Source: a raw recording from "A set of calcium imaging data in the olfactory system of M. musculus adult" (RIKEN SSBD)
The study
In vivo two-photon GCaMP imaging of the adult mouse olfactory system (sensory neuron cell bodies, their axon terminals in olfactory bulb glomeruli, and mitral/tufted cell dendrites and cell bodies), comparing activity during nasal airflow and during odors at several dilutions.

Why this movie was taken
It is one trial (field posterior4, trial 2) of a series giving the same field airflow at rates 50, 100, 200 and 300 (probably mL/min); here the rate is 100. It shows mitral/tufted cell dendrites in olfactory bulb glomeruli. GCaMP (variant not recorded) brightens when calcium rises. Both panels show the same 509 x 509 µm field, 1.99 µm per pixel. Left: fluorescence in gray, lightly smoothed. Right: dF/F against the mean of 0-9 s, blurred 4 µm: black no change, red +30%, yellow +80%, white +150% or more, blue -25%, cyan -50%. 104 frames, 0.429 s apart, 0.0 to 44.2 s, 3-frame running mean. Stimulus times are not recorded; onset near 13 s is only inferred from other sampled trials, and offset is unknown. No motion or bleaching correction; single sniffs cannot be resolved, and fast flicker or banding may be aliasing.

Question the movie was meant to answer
Does calcium in mitral/tufted cell dendrites change during nasal airflow at this rate and, if so, where, when and in which direction?

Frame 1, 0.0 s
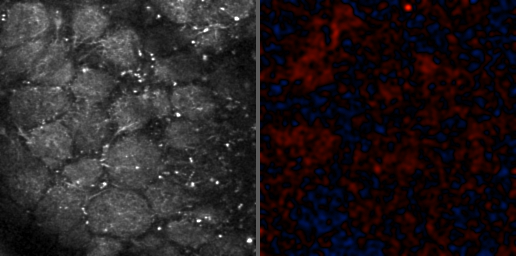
Mitral and tufted cells, the output neurons of the olfactory bulb, fill these glomeruli with GCaMP-labelled dendritic tufts, which form the rounded, finely textured territories roughly 70-125 µm across. Thin labelled processes gather at some glomerular edges, probably dendrites entering or leaving the tufts. The dark seams are probably shells of unlabelled periglomerular cells and glia; the bright specks between glomeruli cannot be identified from this frame.

From other work, sensory axons carrying the same odorant receptor converge on a glomerulus and release glutamate onto these tufts, while local interneurons inhibit both the axon terminals and the dendrites. Some sensory neurons also respond to the mechanical force of air, so airflow without added odor could excite some glomeruli and, through interneurons, suppress others. The trial tests this at a rate of 100.

For now the dendrites are near their resting calcium level, with no strongly active glomerulus. Some tufts sit slightly above their own 0-9 s average and one group slightly below. Because these weak deviations partly follow glomerular territories, they may include spontaneous or breathing-linked input shared by sister dendrites, although slight tissue movement and noise could contribute. None can be credited to the stimulus, whose inferred onset is still about 13 s away.

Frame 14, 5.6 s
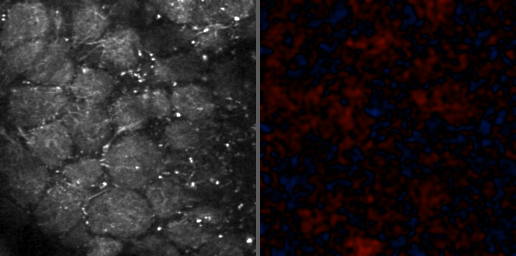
The mitral and tufted tufts are still in spontaneous, pre-stimulus activity, drifting weakly around rest. Many glomeruli dip a few percent below their 0-9 s mean from about 0.9 to 3.4 s, then return to or just above it by 5.6 s. A swing shared so widely could reflect common drive from slow changes in breathing or brain state, or aliased sniff rhythm, but a small focus shift could do the same.

The small glomerulus cut off by the lower edge, just beneath the large lower glomerulus, makes a more local change: its tuft is about 8-12% below its mean until 2.6 s and about 11% above it at 4.7 and 5.6 s, while its neighbours change less. Confinement to one territory favours a real calcium rise in sister dendrites, probably from shared sensory axon input spread by dendritic coupling and glutamate spillover. The larger tuft up and to its left, low at the start, also recovers. These modest swings set the background that an airflow response must exceed.

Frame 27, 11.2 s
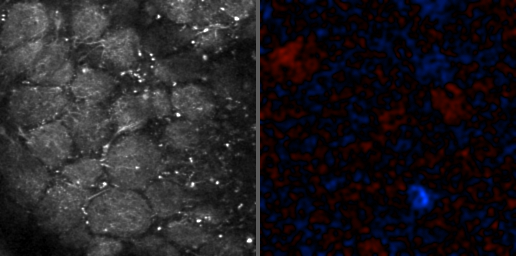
The mitral and tufted tufts now fluctuate glomerulus by glomerulus, replacing the earlier, more shared drift. The inner lower-left tuft, beside the large lower glomerulus on its left, rises around 7.3 s and fades by 9.4 s. A central tuft beside the dendrite bundle is raised by about 10% at 9.4-10.3 s while its small neighbour dips; by 11.2 s the rise has mostly faded and the neighbour is back near its mean. Tufts at upper left and right of centre are then slightly raised.

The strongest change is a loss of calcium, up to about 20%, in part of the tuft on the other side of the large lower glomerulus, clear by 8.6 s and still present at 11.2 s. Its dendrites probably lost tonic sensory drive or came under periglomerular inhibition; the restricted patch suggests that only some of them were affected.

Opposite signs in adjacent glomeruli, with the anatomy steady, argue against a field-wide focus shift. The staggered timing favours spontaneous or breathing-linked input over airflow, although onset near 13 s is only inferred.

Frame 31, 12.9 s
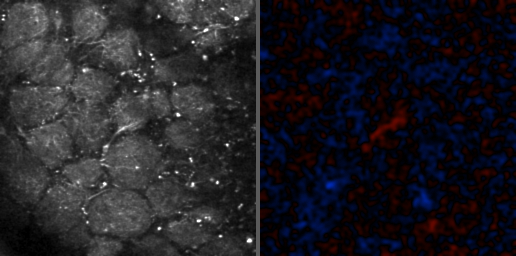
The central tuft and the dendrite bundle at its base carry one brief calcium rise, which lasts longer in the bundle. At 11.6 s the tuft, its small neighbour and the tuft to the right are raised together by about 5-7%. The right tuft then fades, while the bundle strengthens to a peak of about 12% near 12.4 s and stays raised at 12.9 s, when most of the tuft is back near rest. The bundle is probably primary dendrites of sister cells: tuft input may have made them fire, with spikes opening calcium channels along the shafts, and thick shafts clear calcium more slowly. A small shift of this bright bundle is possible, though no paired loss appears along its edge.

The upper-left tuft returns toward rest, and the suppressed patch by the large lower glomerulus weakens by 12.9 s, so that inhibition or loss of drive is probably easing. The inner lower-left tuft dips slightly.

The rise starts over a second before the inferred onset, so it is probably spontaneous; other trials of this field share no consistent pattern at this time. No broad airflow response is visible yet.

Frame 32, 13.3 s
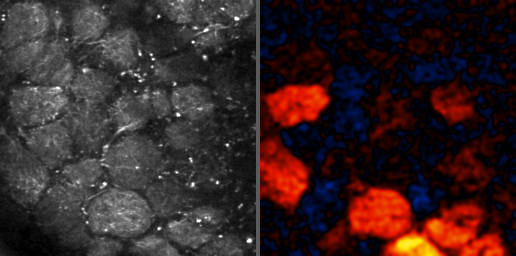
The mitral and tufted cells of selected glomeruli have abruptly joined a strong excitatory response, probably to the airflow, since it begins at the inferred onset near 13 s and the same tufts switch on at this frame in five other airflow trials of this field. Within one frame interval, calcium rises by about 30-35% across the large lower glomerulus, two tufts along the left side and tufts at lower right. It reaches about 65% in a glomerulus cut by the lower edge between the large glomerulus and the lower-right tufts. This lower-edge tuft is not the small one that was spontaneously active earlier; that neighbour stays slightly low. The tuft right of centre rises less.

Each rise fills its territory and stops at its border, as expected if same-receptor axons release glutamate onto all the sister dendrites, with coupling and spillover recruiting the tuft together. Neighbouring tufts stay near rest, so the drive is glomerulus-specific. Mechanically sensitive sensory neurons could supply it: in other rodent work airflow drives about half of glomeruli, with receptor-specific strength (PMC13116878). Trace odor in the air could too.

Several intervening tufts sit slightly low, but most did so at 12.9 s, so new lateral inhibition is not shown. The central bundle's earlier rise is fading, which fits a separate, spontaneous event.

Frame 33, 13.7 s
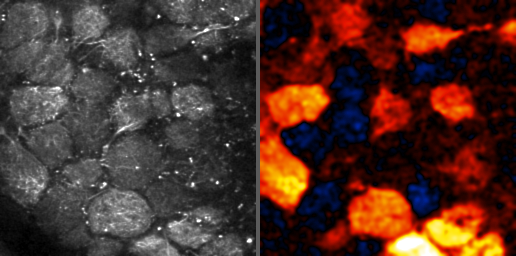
The mitral and tufted cells of a second set of glomeruli appear while the first responses grow. Calcium passes 150% in parts of the lower-edge tuft and strengthens in the left, lower and right-of-centre tufts. At upper right, a tuft near rest at 13.3 s jumps by roughly half, together with a thin process leaving it, probably a dendrite carrying spike-driven calcium. The top tuft and, more weakly, the oblique upper-left tuft and the tuft beside the upper-right one join too. The later start is probably mostly line-by-line scanning, because no tuft near the top of the scan rises at 13.3 s in any of six trials; slower drive is not needed to explain it.

The central tuft and its bundle rise again, more strongly than before, so these cells probably responded to the airflow as well as having their earlier spontaneous event. Their lag behind tufts scanned at the same height is more likely biological.

Several non-responding tufts between active ones dip slightly deeper, within territorial borders. Periglomerular and short-axon cells driven by active glomeruli could now be suppressing them, though the dips began earlier, so loss of tonic drive remains possible.

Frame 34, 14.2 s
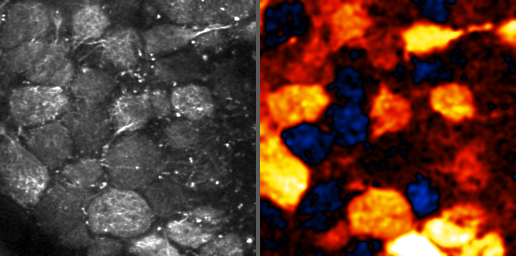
The mitral and tufted cells of the earliest glomeruli have probably already passed their peak, although the averaged signal still climbs everywhere. The late starters climb most: the upper-right tuft goes from roughly 50% to near 90%, and the process leaving it rises too, still consistent with spikes invading a dendrite. The lower-left tuft also strengthens and the lower-edge tuft is mostly beyond 150%, whereas the large lower glomerulus and the upper of the two left tufts gain less. The three-frame average spreads an abrupt step over about a second; undoing it suggests that the large glomerulus jumped past 100% within one frame and has already fallen by about half. Its drive is therefore brief, whereas the lower-left and upper-right tufts are still near full strength.

The tuft wedged between the two left responders loses more calcium, and the loss now fills most of its territory. Light spilling from its active neighbours would brighten it, so this favours real suppression, probably interneuron inhibition added to the earlier dip. The column of low tufts beside it barely changes, so inhibition there remains less certain.

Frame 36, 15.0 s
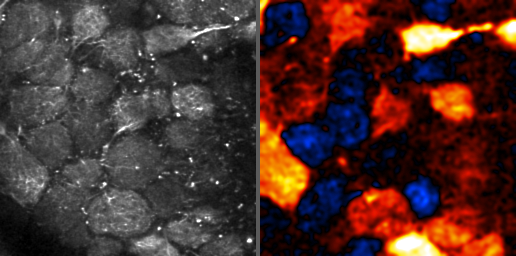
The mitral and tufted cells now split into brief and longer responders. Calcium in the upper of the two left tufts collapses from about 55% above baseline to a faint residue of about 15% in under a second, while the large lower glomerulus and the lower-right tufts lose half or more of their rise. The lower-left tuft started just as early yet loses less than a third, and the upper-right tuft and its process climb on to about 130% and 70%. A common end of airflow would not easily explain this mixture; more likely each glomerulus differs in sensory adaptation and in interneuron feedback onto its axon terminals and dendrites.

The suppressed tufts deepen together: the wedged tuft, the column beside it and the tuft next to the large lower glomerulus. The column's further fall strengthens the case for inhibition there. Less light spilling from fading neighbours could add a little, and slow calcium clearance and GCaMP unbinding would make any dip lag its cause.

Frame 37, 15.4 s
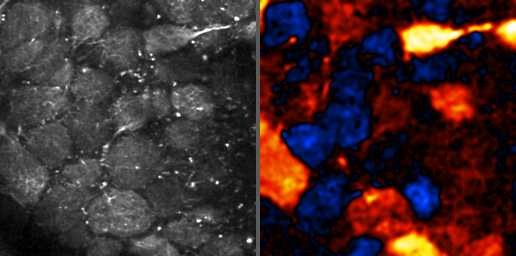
The mitral and tufted cells are losing excitation across most active glomeruli while suppression spreads to new ones. The top, central and right-of-centre tufts and the lower-right group fade, and the lower-left and lower-edge tufts, which had held up, now drop clearly too. Brief and sustained responders therefore look more like a range of decay times than two classes. Falling sensory drive or growing presynaptic inhibition could explain this. The upper-right tuft and its process stay near their peak, so not all drive has ended.

Between the top and upper-right tufts, a tuft that had briefly risen by about 15% at 14.2 s and was back at rest by 15.0 s now falls below baseline across much of its territory, so its cells pass from weak excitation to suppression in about a second. Its upper-right neighbour is still bright, so loss of spilled light is an unlikely main cause; delayed interneuron inhibition is more plausible. The upper-left tufts, including the oblique one that had risen by about a quarter, also slip below baseline in patches. The wedged tuft hardly deepens, perhaps because its inhibition has levelled off or little tonic calcium remains to lose.

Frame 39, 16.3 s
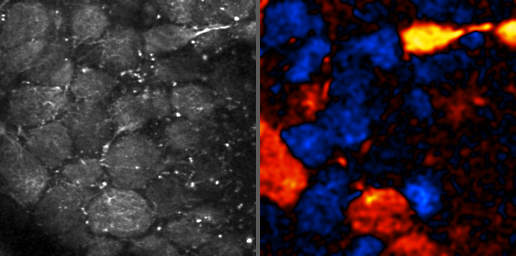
The mitral and tufted cells are still winding down, and the longest-lasting responder has now joined the decline. The upper-right tuft and its process slip together by about a third, as expected if both follow the same cells' firing, yet stay strongly raised. The lower-edge tuft falls from about 80% to roughly 25%, the right-of-centre tuft loses most of its rise, and the top and central tufts are near rest. A short stretch at the base of the central bundle stays slightly raised, fitting slower clearance from thick shafts.

The decline is not uniform: the large lower glomerulus and the upper left tuft, which faded early, hold or rise slightly. Renewed sniff-linked drive or easing presynaptic inhibition could do this, but the change is small.

Suppression spreads through the upper-left tufts and the tuft beside the upper-right responder, and into the central tuft's small neighbour. The oblique upper-left tuft and the tuft beside the upper-right responder, both weakly excited two seconds earlier, are now 13-15% below baseline. The wedged tuft stays low without deepening. Interneuron inhibition outlasting the excitation is plausible, though reduced tonic sensory drive would look similar.

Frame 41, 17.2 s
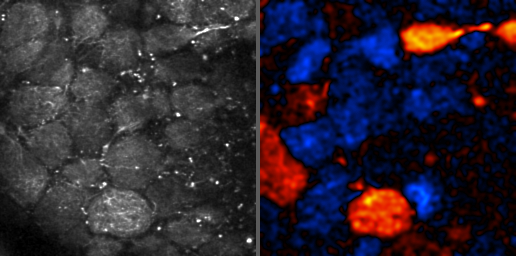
The mitral and tufted cells of the large lower glomerulus are being excited again while most other responders still wind down. Calcium rises across almost the whole tuft, from about 24% to 37%, mainly by 17.2 s, turning the slight hint at 16.3 s into a clear rebound. In the same interval the neighbouring lower-edge tuft falls from roughly 25% to near rest, the lower-left tuft loses about a third of its remaining rise and the upper-right tuft and its process drop together. A shared change in airflow would not easily give opposite signs next door; renewed sniff-linked sensory input or local release from presynaptic inhibition is more likely. The upper of the two left tufts stays flat near 10%, so it has not joined this rebound.

The right-of-centre tuft passes from slightly raised to slightly below baseline, so excitation there gives way to weak suppression, perhaps delayed interneuron inhibition or reduced drive. The tuft beside the rebounding glomerulus stays low without deepening, so its suppression does not simply follow that neighbour's activity.

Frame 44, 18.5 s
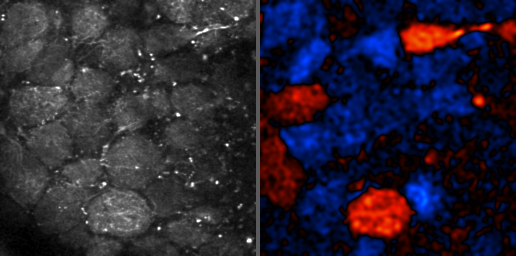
The mitral and tufted cells of the upper left tuft are now being re-excited, about a second after the large lower glomerulus. Patchy residual calcium near 10% at 17.2 s fills in gradually until a rise of about 18% covers most of the territory by 18.5 s. The large lower glomerulus meanwhile peaks near 17.6 s and then loses about a third of its rise. Staggered rebounds in two early-fading glomeruli fit local release from presynaptic inhibition or recovery of adapted sensory input, although slow sniff-linked drive remains possible.

The lower-left tuft keeps fading beside the upper left one, and the upper-right tuft declines with its process and an active patch at the right border, so excitation is being redistributed rather than restored everywhere.

Suppression persists in the wedged tuft, the upper-left tufts and the tuft beside the large glomerulus, with little net change. Such stability suggests sustained interneuron inhibition or a lasting loss of tonic drive, largely independent of the neighbours' rises and falls.

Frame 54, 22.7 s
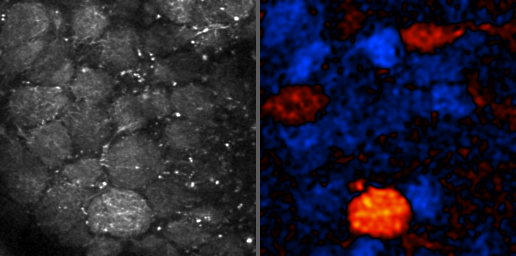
The mitral and tufted cells of the large lower glomerulus sustain their second excitation in waves instead of letting it decay: calcium dips to about 23% near 18.9 s, doubles to about 48% near 20.6 s, falls to 29% by 21.9 s and climbs again by 22.7 s. The upper left tuft runs opposite, weakest at 20.2-20.6 s and stronger at 21.5-21.9 s, so neither a focus shift nor one shared change in drive explains both. Local cycles of sensory input and inhibition could, as could sniff-locked activity at different phases, aliased into slow waves. Other trials at this rate carry similar waves with peaks at other times, so the waves are not locked to the stimulus.

The lower-left tuft reaches rest, mostly by 20.6 s, while the upper-right tuft and its process decline overall, as expected if sensory drive is fading or adapting there.

The suppressed tuft beside the large glomerulus slowly recovers although that neighbour stays active, and the wedged tuft eases only slightly by 22.7 s. Suppression persists in the upper-left tufts and beside the upper-right responder, so inhibition, or loss of tonic drive, is lifting glomerulus by glomerulus.

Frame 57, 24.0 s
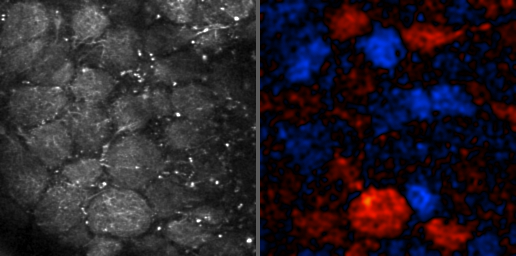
The mitral and tufted cells now shift their excitation between glomeruli: little changes until 23.2 s, then by 24.0 s calcium halves in the large lower glomerulus and falls almost to rest in the upper left tuft. Meanwhile the top and lower-right tufts, early responders that had faded, rise again, as more weakly do the inner lower-left tuft and the small tuft above it. The small lower-edge tuft beneath the large glomerulus, suppressed since the first response, climbs from about 13% below baseline to 7% above.

The end of airflow is the likeliest trigger. Five other trials, at rates 50 to 300, switch in the same glomeruli within about half a second of this moment, and at 200 and 300 the still-active lower-edge responder begins to collapse then. Airflow would thus have lasted about 10 s. Relief from interneuron inhibition could then re-excite some cells as sustained drive falls elsewhere. The upper-right tuft and its process barely decline, so their calcium does not simply follow the flow.

Suppression lifts in much of the left column and the upper-left corner, yet deepens in the central tuft's small neighbour. Beside the large glomerulus, recovery has stalled: the suppressed patch shrinks but its core deepens, suggesting inhibition, or loss of drive, persists in a subset of dendrites.

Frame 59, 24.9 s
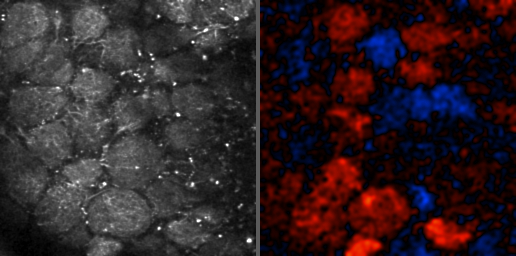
The mitral and tufted cells are being re-excited more widely, turning the hints at 24.0 s into a second wave. Calcium climbs steadily in the inner lower-left tuft, the small tuft above it and, most steeply, the small lower-edge tuft, which reaches about 32%; the lower-right tufts peak by 24.5 s. Tufts that were suppressed during the first response join: the tuft below the top one and a small tuft beneath the upper-right responder rise to modest levels. Thin processes between the left column's tufts brighten too, probably dendrites carrying spike-driven calcium, though a slight focus change could contribute there.

Meanwhile the large lower glomerulus keeps falling and the upper-right tuft weakens as its process fades toward rest. This opposition argues against a field-wide artefact. It fits the end of airflow, seen at the same time in other trials of this field, releasing some glomeruli from inhibition while others lose drive. A true off response is also possible: periglomerular-layer neurons in mouse bulb can fire at odor offset (PMC3578271).

The upper-left tufts, wedged tuft and patch beside the large glomerulus recover further. Suppression persists from the central tuft to the right-of-centre tuft, so there inhibition, or loss of tonic drive, outlasts the switch.

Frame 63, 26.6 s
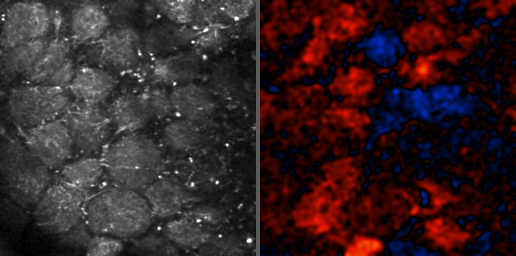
The mitral and tufted cells along the left side and upper left are completing their switch from suppression to weak excitation, while the large lower glomerulus loses its second response and nears rest by 26.6 s. The oblique upper-left tuft moves most, from baseline to about 20% above it, and the rise links the top tuft to its left neighbours by 25.7 s. Release from interneuron inhibition, or returning sensory drive, could produce it.

The small tuft beneath the upper-right responder climbs to a local peak of about 34%, and the small lower-edge tuft stays high at 36-39%, while the lower-right tufts hold near 14%.

Beside the large glomerulus, dendrites around the suppressed core now rise above rest, suggesting that inhibition or lost drive persists in only a few. The tuft's outline sharpens and thin gains trace its borders, so a slight focus change may contribute here and to the broad left-side rise, although the field does not shift sideways.

Suppression beside the upper-right responder and from the central to the right-of-centre tuft hardly changes.

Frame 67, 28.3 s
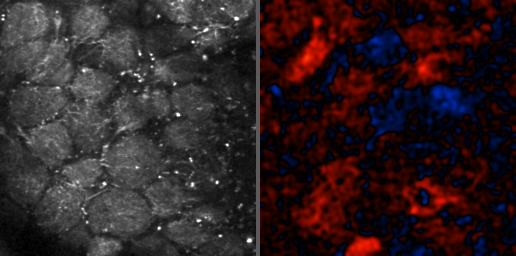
The mitral and tufted cells are letting the second wave subside, but one upper-left tuft bucks the trend. This oblique tuft gains calcium mainly by 27.5 s and holds it near 28% to 28.3 s, while the top tuft beside it and the left-column tufts fade. Sister dendrites there are probably receiving fresh sensory drive or lasting release from inhibition. A thin loss along its inner flank could mean slight movement, but the gain fills the tuft's territory, so movement alone is unlikely.

The inner lower-left tuft weakens and the lower-right tufts near rest, whereas the small lower-edge tuft stays clearly raised.

Suppression now breaks up glomerulus by glomerulus: the central tuft's small neighbour recovers most of the way by 28.3 s, while the central and right-of-centre tufts on either side stay low. The tuft beside the upper-right responder begins to ease only by 28.3 s. Inhibition is probably waning, or tonic drive returning, locally. The suppressed core beside the large lower glomerulus persists inside its raised rim.

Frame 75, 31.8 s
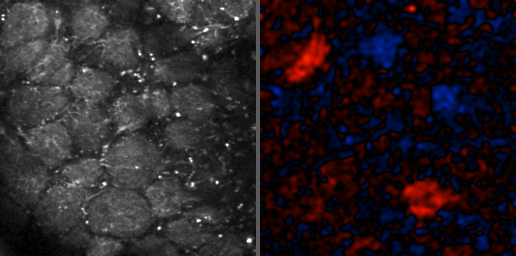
The mitral and tufted cells of the tuft beside the large lower glomerulus complete a switch from suppression to excitation. Calcium first strengthens around the rim, by 29.6-30.0 s. The depressed core then fills between 30.5 and 31.3 s, and by 31.8 s the whole territory is raised by about 15%. This weakens the earlier idea that tissue movement drew the rim. More likely the last inhibited dendrites were released, or regained sensory drive, as sister cells became active together.

Elsewhere the second wave ends in sequence. The small tuft beneath the upper-right responder collapses by 29.6 s, and the small lower-edge tuft fades throughout the interval to reach rest by 30.9 s. The inner lower-left tuft and the one below the top tuft mostly fade by 31.3 s. The oblique upper-left tuft holds, so some drive is lasting.

The central tuft nears rest, and its small neighbour dips again near 30.0 s before rising slightly. Suppression persists right of centre and, beside the upper-right responder, eases then returns, so inhibition or tonic drive still fluctuates locally.

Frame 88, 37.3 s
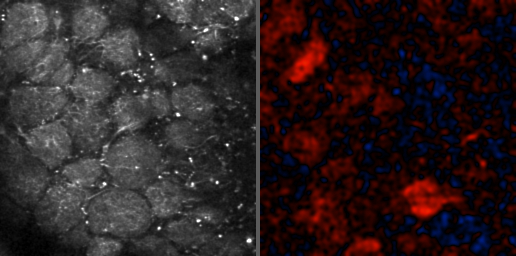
The mitral and tufted cells of tufts that were suppressed during the first response are being weakly re-excited, while the two newest active tufts hold calcium. The tuft beside the large lower glomerulus stays raised throughout, near 19%; the oblique upper-left tuft peaks at about 34% near 35.6-36.1 s, then eases. The wedged tuft between the two left responders, once among the most suppressed, rises to about 10% by 34.3-35.2 s, fades by 36.5 s and returns by 37.3 s. The tuft below the top one is slightly raised from 33.5 s, followed mainly by 35.6 s by the small lower-edge, inner lower-left and upper-left corner tufts. The first responders themselves stay near rest. This staggered order suggests separately regulated input, perhaps aliased sniff-linked drive, rather than one stimulus event.

Suppression is nearly gone. The tuft beside the upper-right responder recovers, dips again at 35.2 s, then nears rest; the right-of-centre tuft reaches baseline by about 35 s, leaving only a weak loss above and beside it. The lower-right tufts fall very slightly below baseline, perhaps through inhibition recruited by their active neighbour or reduced drive.

A thin process right of centre brightens from 33.5 s to a peak near 36.9 s, possibly a spiking dendrite, though slight focus drift could reveal it.

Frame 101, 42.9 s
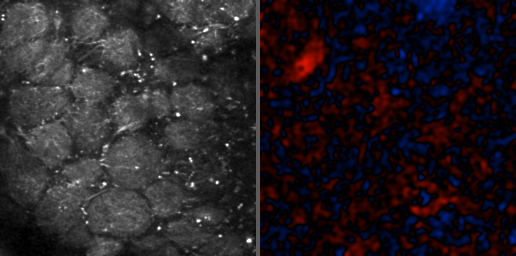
The mitral and tufted cells are settling toward rest as the late activity runs down. The tuft beside the large lower glomerulus stays excited, near 19%, through 39.1 s and fades slightly by 41.2 s. Its core then collapses by 42.1 s and dips below baseline at 42.9 s, while part of the rim stays raised. The core that filled last now empties first, supporting a separately controlled subset of dendrites, probably under local periglomerular inhibition, though uneven loss of sensory drive is possible.

The wedged tuft fades by 38.2-39.1 s, the small lower-edge tuft by 40.3 s and the inner lower-left tuft gradually by 42.9 s. The tuft between the top and upper-right responders, long suppressed, now pulses to about 9% at 38.2 s and again at 41.2-42.1 s, perhaps aliased sniff-linked input. The oblique upper-left tuft remains clearly active, dipping to about half near 40 s and partly returning.

A tuft at the top border, above the upper-right responder, falls about 10% below baseline by 42.9 s, from late inhibition or reduced tonic drive, while the upper-right tuft itself stays near rest. The weak suppression of the lower-right tufts is too small to follow reliably as their active neighbour collapses.

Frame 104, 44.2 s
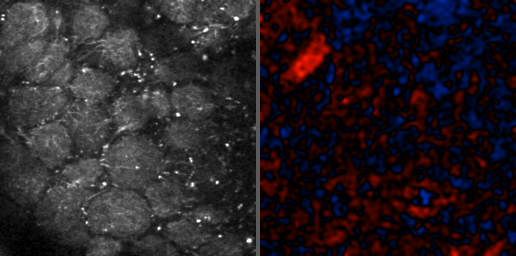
The mitral and tufted cells of the oblique upper-left tuft strengthen their activity again while most others stay near rest. Calcium rises from about 21% to 29% by 43.8 s and then holds across the tuft, stopping at its border, so its activity at 42.9 s was not simply running down. Renewed or lasting sensory drive to sister dendrites is likely, although a thin loss along its flank allows for slight movement.

The central tuft's weak rise fades. The tuft at the top border above the upper-right responder stays about 10% below baseline and weak losses widen around it, perhaps from interneuron inhibition or less tonic drive. Beside the large lower glomerulus, the core deepens to 10-15% below baseline inside its raised rim, again suggesting separately controlled dendrites.

Across the trial, dendritic calcium rose strongly in selected glomeruli near the inferred 13 s onset, then diverged into decay, rebound and suppression, and switched pattern near 24 s. Repetition across other trials makes airflow and its end the probable causes of those two changes; the scattered activity after about 30 s repeats less well and cannot be assigned.

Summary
Sensory axons excite mitral/tufted dendrites within each glomerulus, while interneurons inhibit them. Before 13 s, calcium fluctuated weakly, sometimes with opposite signs in neighbours. At 13.3-13.7 s, selected whole tufts rose abruptly, reaching from about 20% to over 130%, while several intervening tufts lay below baseline. Decay times then differed. By 17.2 s, most responders had faded, but the upper-right tuft and its process remained strongly raised, the large lower glomerulus was rebounding and suppression was widespread. The large glomerulus then stayed active in waves until about 23 s.

From 24.0 s, a weaker second wave peaked around 26 s, mostly in tufts that had been suppressed: the small lower-edge tuft, the inner lower-left tuft, the left column and a small tuft beneath the upper-right one. Activity then continued locally, and by 44.2 s only the oblique upper-left tuft was clearly raised. Sensory drive with delayed inhibition probably explains the early sequence, and the end of airflow the second wave; later causes are unresolved.

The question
The movie answers most of it. Dendritic calcium changes in both directions, by glomerulus. Excitation appears at 13.3 s and is clear at 13.7 s along the left side, in the large lower glomerulus, at the lower edge and lower right, and in central, top and upper-right tufts. Suppression of tufts between them deepens by 15.0 s and is broad at 17.2 s; some dips preceded 13 s in this trial. The pattern switches at 23.6-24.5 s. Five other trials of the field (two at 100, one each at 50, 200 and 300) repeat the onset pattern at the same frame and the switch within about half a second, so onset near 13.5 s and offset near 23.5 s are probable, though still not recorded. There is no no-flow control, and trace odor in the air is not excluded. In those trials the large glomerulus's sustained phase is strong at 50 and 100, weaker at 200 and absent at 300, whereas the lower-edge responder lasts to the switch only at 200 and 300. With so few trials this only suggests rate dependence.

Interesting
1. Several glomeruli reverse sign. Left-column and inner lower-left tufts low at 13.7 s are raised at 26.6 s, whereas the right-of-centre tuft does the opposite. Because this recurs at the same time in other trials, it is probably tied to the end of airflow, as rebound from inhibition or an off response. In other work, strong lateral inhibition reached a mitral/tufted cell from only about 5% of surrounding glomeruli (PMC6367436), so the broad suppression may owe more to weak inhibition or lost tonic drive. Recorded flow times, varied durations and silencing of periglomerular or short-axon cells would test it.

2. Beside the large lower glomerulus, the tuft's core and rim separate: the core is depressed inside a raised rim at 26.6 and 44.2 s. Subsets of dendrites may be inhibited separately. The field does not shift sideways, but focus could contribute, so confidence is moderate; volumetric imaging with sparse labelling would help.

3. The upper-right tuft and its process outlast most responders, remaining bright together at 17.2 s, as the tuft does in other trials. Slowly adapting sensory input or weak presynaptic inhibition could explain this. The persistence is clear, the mechanism speculative. Imaging axon terminals and dendrites together, with GABA-B receptors blocked, would separate these possibilities.

